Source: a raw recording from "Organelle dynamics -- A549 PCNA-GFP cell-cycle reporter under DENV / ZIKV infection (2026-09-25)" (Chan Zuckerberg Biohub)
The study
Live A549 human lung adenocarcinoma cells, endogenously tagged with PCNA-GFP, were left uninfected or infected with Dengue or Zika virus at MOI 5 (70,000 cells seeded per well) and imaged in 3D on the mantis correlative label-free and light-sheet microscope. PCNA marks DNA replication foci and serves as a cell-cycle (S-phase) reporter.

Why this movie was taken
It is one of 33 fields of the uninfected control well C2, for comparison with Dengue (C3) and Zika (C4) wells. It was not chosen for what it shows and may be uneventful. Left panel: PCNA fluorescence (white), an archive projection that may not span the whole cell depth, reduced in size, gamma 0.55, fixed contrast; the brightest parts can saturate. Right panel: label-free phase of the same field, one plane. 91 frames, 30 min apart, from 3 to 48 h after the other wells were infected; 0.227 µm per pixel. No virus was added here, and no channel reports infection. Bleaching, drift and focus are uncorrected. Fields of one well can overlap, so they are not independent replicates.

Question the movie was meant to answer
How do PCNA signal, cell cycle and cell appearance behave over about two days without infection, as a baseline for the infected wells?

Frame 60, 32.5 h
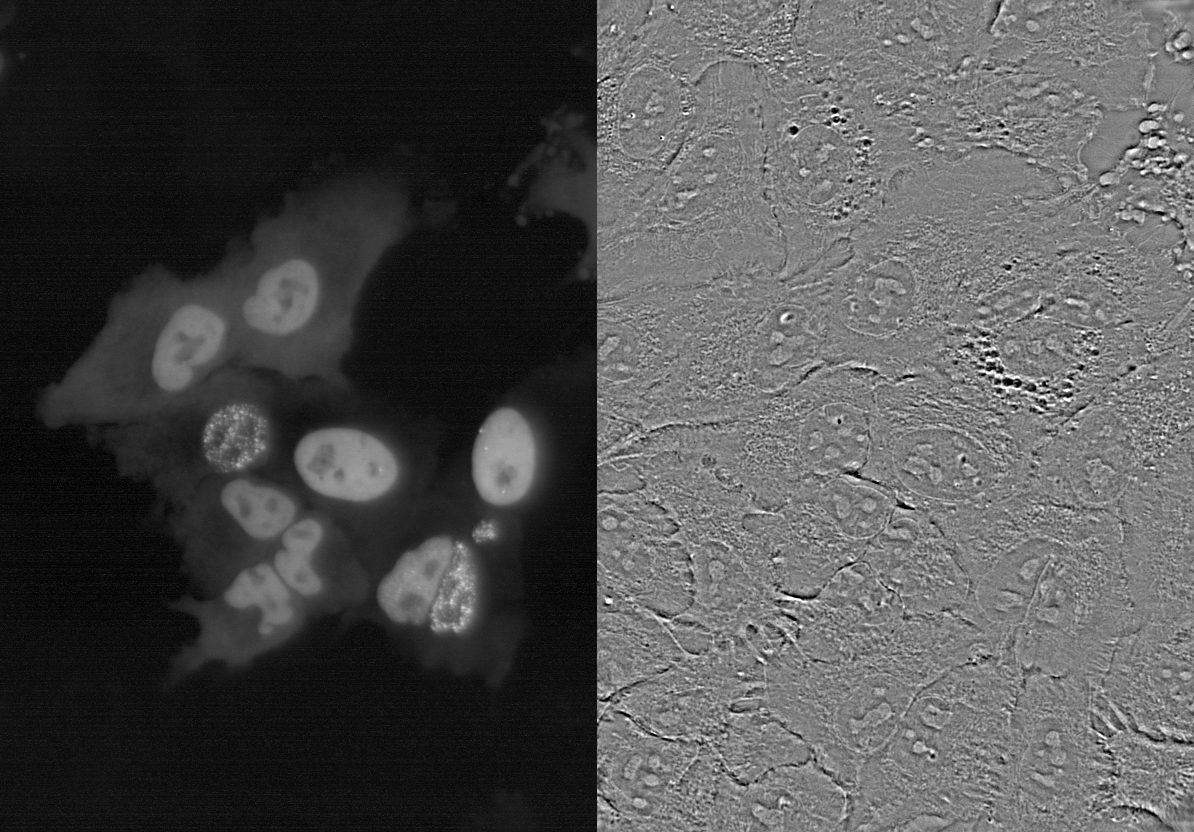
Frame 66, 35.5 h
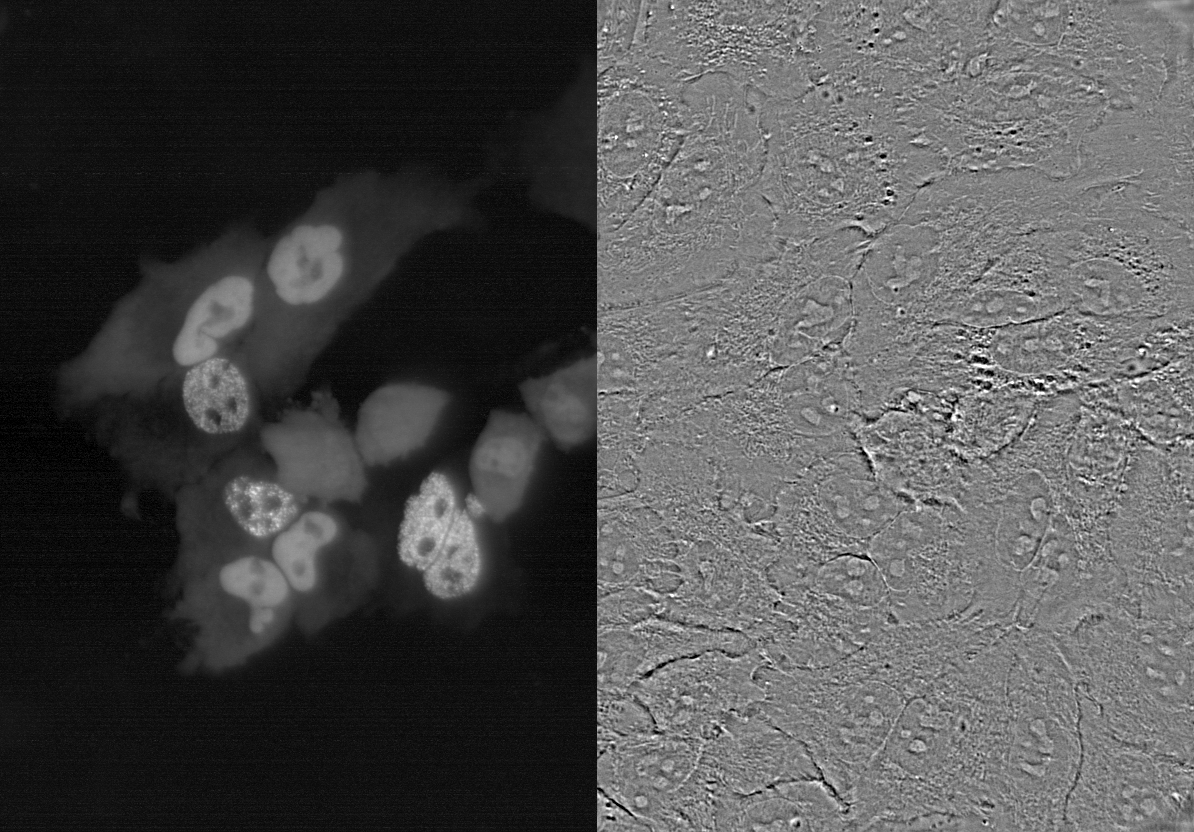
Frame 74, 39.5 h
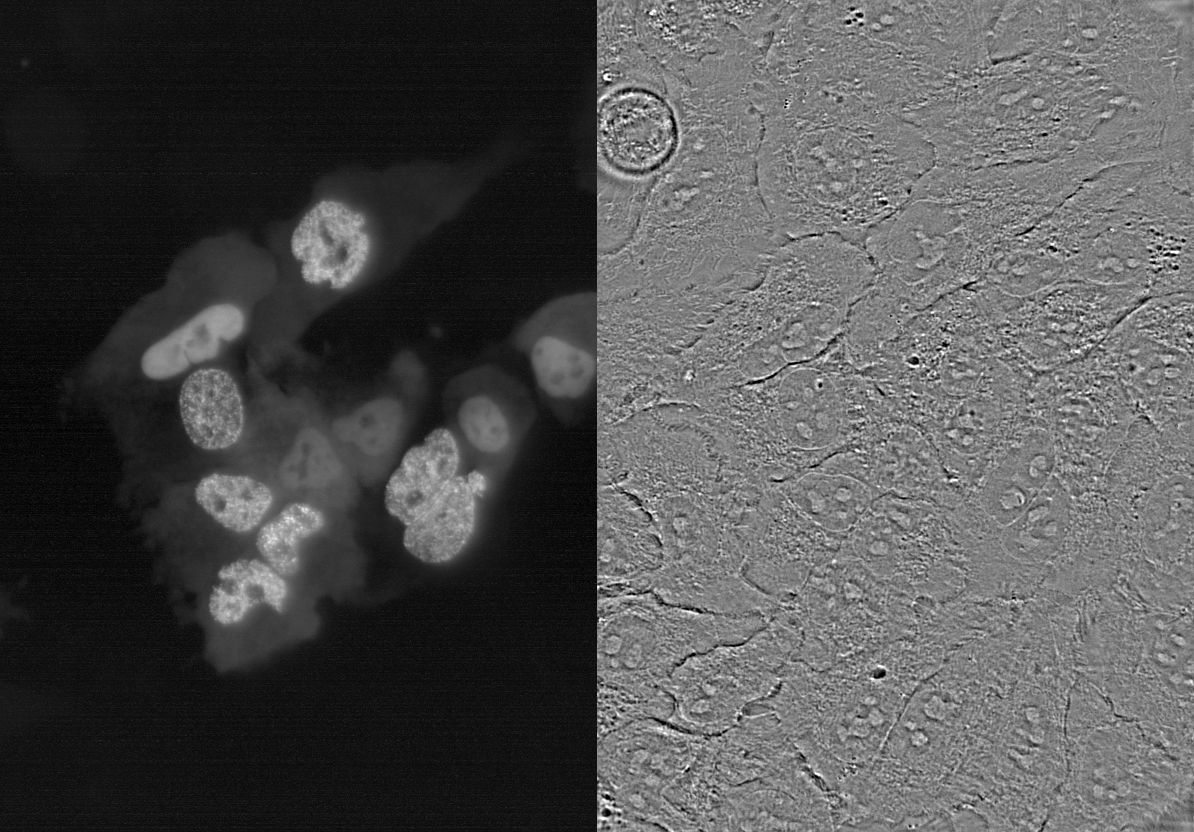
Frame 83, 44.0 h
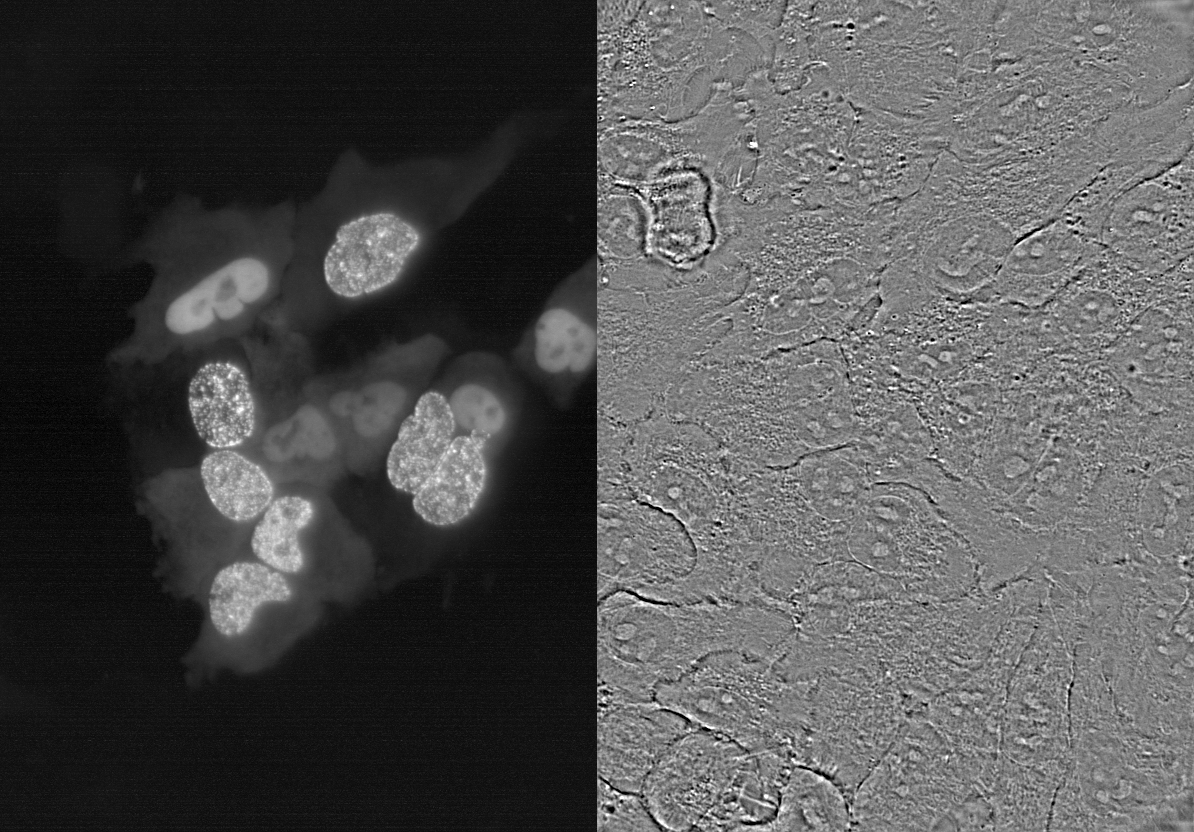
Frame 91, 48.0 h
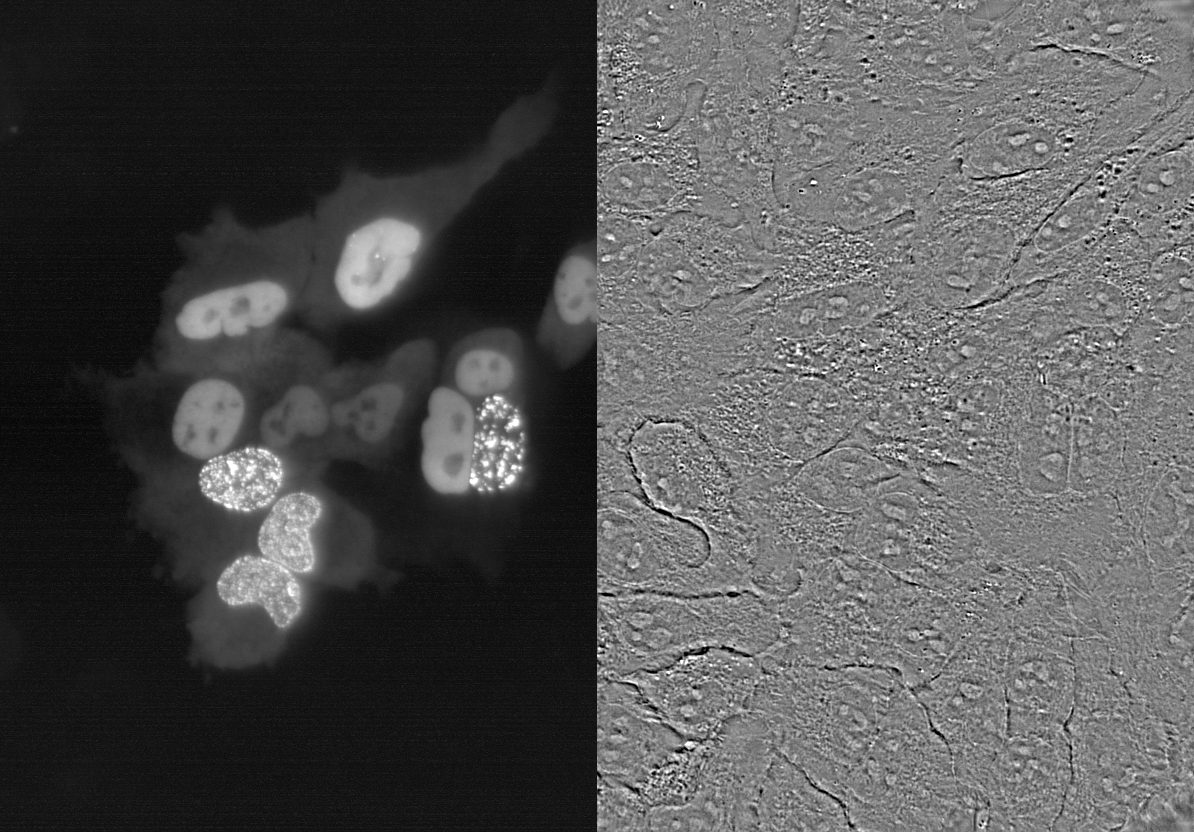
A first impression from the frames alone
The nuclear bud seems to lose its soluble PCNA and does not refill when replication ends. At 31 h the bud is filled with PCNA, much like its parent nucleus, and it carries foci from 32.5 h. From about 41.5 h its interior is dark and PCNA lines only its edge. At 46.5 h a rim or spots remain, and by 48.0 h the body is no longer evident. Every large nucleus here does the opposite when replication ends: released PCNA refills the nucleoplasm evenly and brightly. The missing refilling suggests that the bud lost import or its envelope's integrity during S, leaving only chromatin-bound clamps, which then came off. Reabsorption into the parent, movement behind or over it, or loss of focus could also explain the disappearance. The notes treat the rim as a normal shift to peripheral replication, which does not account for the end state.

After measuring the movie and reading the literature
Nuclear bud darkens before its parent finishes replicating
A small bud on one nucleus loses its visible PCNA, a DNA-copying protein, but its parent nucleus is still copying DNA when the film stops, and a bud in another field that was just as dark refilled when its parent finished, so the missing refill is not evidence of a damaged bud.

The deciding test, filming this bud after its parent leaves S phase, cannot be made: the movie stops first. Nor is there a DNA, envelope or import marker.

What is seen, in one bud, is this. Near the right edge of an uninfected field, a nucleus pushes out a bud at 29 h. A neck joins them, and a tail still faces the parent at 34-35 h. Before replication the bud is as full of PCNA as its parent, 225 against 246. It enters S in the same frame, passes through foci, then a rim from about 41.5 h, then scattered spots, and shows nothing convincing at 48.0 h. Until about 43.5 h another nucleus overlaps it, so its interior cannot be judged; clear darkening starts near 45 h.

The first reader's inference fails on timing. The left nucleus refills at 47.5 h, but the bud grew from the right nucleus, which is still full of large foci in the last frame. In 12 of 12 detected S exits, the level between foci rose within one frame (before/after ratio 0.51-0.86). A refill is therefore expected at S exit, which this parent has not reached.

Another uninfected field supplies the missing end, once. In field_C_2_0087 an attached bud is a faint disc (net 9-18) in frames 50-58, rises to 59 at frame 59 and 132 at frame 60 as its parent finishes, and stays filled until mitosis. A dark bud can thus still refill, and the same measurement detects it.

Some measurements go against my reading. The bud (111-166) is darker than its parent's gaps (198-267) in frames 88-91. Blur from foci brightens those gaps, and the control bud was also far below its parent's, yet refilled. PCNA released by the left nucleus did not visibly fill the bud. One published study found a constant bound-to-free ratio through S. The control bud had no rim and only a few spots.

The best explanation is a bud that finishes slightly before its parent while free PCNA is low. Shared PCNA, an intact envelope and a later refill are inferred, not shown. Rupture is possible but has no specific support. The projection may omit depth, so movement out of it could produce the last frame and perhaps part of the fading; an outlined area in phase may or may not be the bud.

The record has no paper. The nearest paper opened, PMC3447815, describes PCNA returning to a nucleoplasmic pool between foci. Stalked buds and micronuclear rupture are also known. Only this filmed example is left as new, and no wider claim about buds follows from two.

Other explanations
1. Rupture or loss of import in S (first reader): about 12%. For: interior falls to haze, below the parent's gaps; PCNA released inside a sealed, separate bud should stay there. Against: orderly filled-foci-rim-spots sequence starting with the parent; one control bud equally dark refilled. No envelope, NLS or DNA reporter, so untested.
2. Moved out of the projected depth or behind the parent: about 12%. For: the projection may omit depth, and bud and parent shift relative to each other. Against: spots fade over frames 85-90 beside, not under, the parent. Not excludable, above all for frame 91.
3. Reabsorption into the parent: about 5%. For: contact or overlap for much of frames 66-86. Against: spots separate from the parent at frame 90; a smooth outlined area remains in phase but may be a cell margin.
4. Bleaching, saturation or general defocus: about 1%. Other nuclei in the same frames are bright and sharp.

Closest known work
Nearest: PMC3447815 (opened, passages): live endogenous PCNA; clamps return to a nucleoplasmic pool before re-associating; patterns change through S. Same: pool logic and peripheral pattern. Differs: no buds in the passages read.
PMC4725372 (opened, passages): bound and freely diffusing PCNA in a roughly constant ratio through S. Same: pool exchange. Differs, and counts against a strong late-S fall in free PCNA; HeLa, no buds in the passages read.
PMC5464964 (opened, passages): endogenous mRuby-PCNA; foci largest at the end of S, uniform in G2. Differs: whole nuclei.
PMC3206950 (opened, passages): stalked nuclear buds, most frequent in early S, often lamin B1-negative and said not to replicate. Differs: this bud shows replication foci.
PMC8080619 (opened, passages): micronucleus rupture review; basis for the rupture rival.
PMC8605325, PMC6910827: search abstracts only.
What is left as new: only the filmed case of a bud darkening in S and, in one control, refilling with its parent. I found no report of it in six queries.

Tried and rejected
My first comparison for the left nucleus (176 before, 345 after) mixed a 5th percentile with a median; it is replaced by the same statistic, 186-208 before and 300-321 after. Control-bud values at frames 51 and 55 were dropped: my marks missed the disc. Automatic tracking of small bodies gave mostly nuclear fragments and blebs. Row profiles past the bud did not separate a weak bud from haze. Phase did not settle whether the body remains. The two filled micronuclei in field_C_2_0395 did not enter S, so they give no test.

